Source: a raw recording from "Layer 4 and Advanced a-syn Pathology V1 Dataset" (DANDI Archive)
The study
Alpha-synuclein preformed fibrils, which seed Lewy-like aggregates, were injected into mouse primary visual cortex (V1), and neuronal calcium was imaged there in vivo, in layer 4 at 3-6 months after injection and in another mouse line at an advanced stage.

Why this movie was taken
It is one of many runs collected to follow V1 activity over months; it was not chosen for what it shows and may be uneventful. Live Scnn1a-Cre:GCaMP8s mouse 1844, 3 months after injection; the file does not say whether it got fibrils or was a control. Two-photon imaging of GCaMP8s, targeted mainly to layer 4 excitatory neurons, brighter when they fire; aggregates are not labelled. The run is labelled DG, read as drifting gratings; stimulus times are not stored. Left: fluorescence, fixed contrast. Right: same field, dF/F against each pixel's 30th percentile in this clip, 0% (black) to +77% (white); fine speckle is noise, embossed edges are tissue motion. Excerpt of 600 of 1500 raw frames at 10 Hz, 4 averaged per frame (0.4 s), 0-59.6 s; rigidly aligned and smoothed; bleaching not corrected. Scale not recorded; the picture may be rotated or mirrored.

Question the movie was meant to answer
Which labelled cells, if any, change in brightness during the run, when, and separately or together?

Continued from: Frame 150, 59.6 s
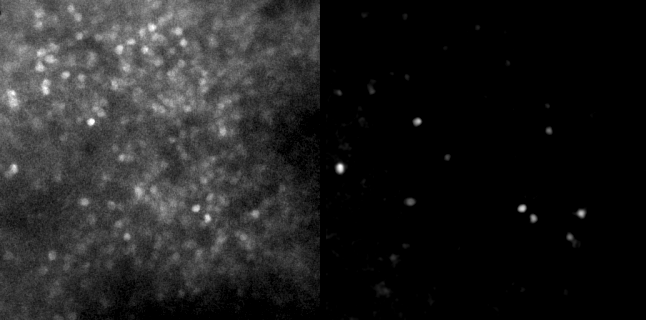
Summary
Layer 4 excitatory neurons receive thalamic input and send it mainly to layer 2/3. Spikes admit calcium, which brightens GCaMP8s until it is cleared. Two processes run together here. Activity in somata moves among small, overlapping sets: two upper-group somata led at 0.0 s, a new local set joined by 1.2 s, single cells led in turn from 14.8 to 18 s, activity shifted to cells between and within the lower group (21.2-45 s), moved to sparse-side upper cells at 48.4-49.2 s and returned to the lower group by 51.6 s. Beneath this, the neuropil rises and falls about every four seconds, with troughs near 3.6, 7.6, 11.6, 20.0, 23.6, 28.0, 31.6, 36, 39.6, 47.6, 51.6 and 59.6 s, a shallow one near 15 s, and lapses such as 55.6 s. The troughs are deeper in densely labelled tissue, and somata stay sharp at most of them, so focus, motion or stray light explains them poorly. Withdrawal of shared input probably does. The same beat is present in four other grating runs from this dataset, weakly in one, and absent from the one spontaneous run compared, so it probably follows the grating cycle. Gratings are known to drive neuropil more reliably than somata in layer 2/3 (PMC5519560). The background partly recovers at 56-58 s, so bleaching is not the main reason it is darker mid-clip.

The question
Yes: many labelled neurons change, mostly separately. One upper-group soma is strong at 0.0 and 5.6 s but near baseline at 13.2 s, a lone neuron beside the lower group bursts repeatedly from 24.0 to 44.8 s, and a field-edge soma leads at 59.2-59.6 s. Some small sets change together, including an adjacent pair at 28.8 s, lower-group cells at 40.4 and 44.4 s, and others at 58.4-59.2 s. At most about a quarter of the 90 most active cells are up in any frame, so I saw no whole-population volley. The neuropil, by contrast, changes across the whole field on the four-second beat. Troughs hide weak responses in dF/F. Which grating drove which cell, or whether pathology altered the responses, cannot be judged.

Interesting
1. Single neurons keep time with the four-second beat but choose different moments. One upper-group soma flares near 11.2, 15.2, 24, 27.2, 31.6, 39.2 and 43.2 s, usually just before a trough, while a lower-group soma rises just after troughs, for example near 24.8, 28.8, 32.8, 40.8 and 44.8 s. A corner soma fires at the troughs themselves (7.2, 20.0, 28.0, 36.4-36.8 s). Skipped cycles suggest tuning to particular gratings, and the different phases suggest onset, sustained and offset responses. I am fairly sure of the timing, less of the cause. Stimulus-aligned traces and a grey-screen run would test it.

2. Neighbours couple loosely. A field-edge pair brightens together at 28.8 s, but only one returns at 32.8 s. A lower-group pair instead rises together at both 40.4 and 44.4 s, with one member then fading sooner. They may share input but differ in tuning. I am moderately sure, because neuropil or optical spillover could inflate the pairing. Noise correlations across repeated gratings would test it.

3. Some cells stay active for seconds. One upper-group soma is bright from 0.0 to at least 5.6 s, and a pair between the groups is active from 21.2 to 26.4 s, its brighter member changing. This could be sustained drive, high excitability or slow calcium clearance; I am unsure which. Targeted electrical recording with imaging would distinguish them, and comparing fibril with control mice would test any link to pathology.

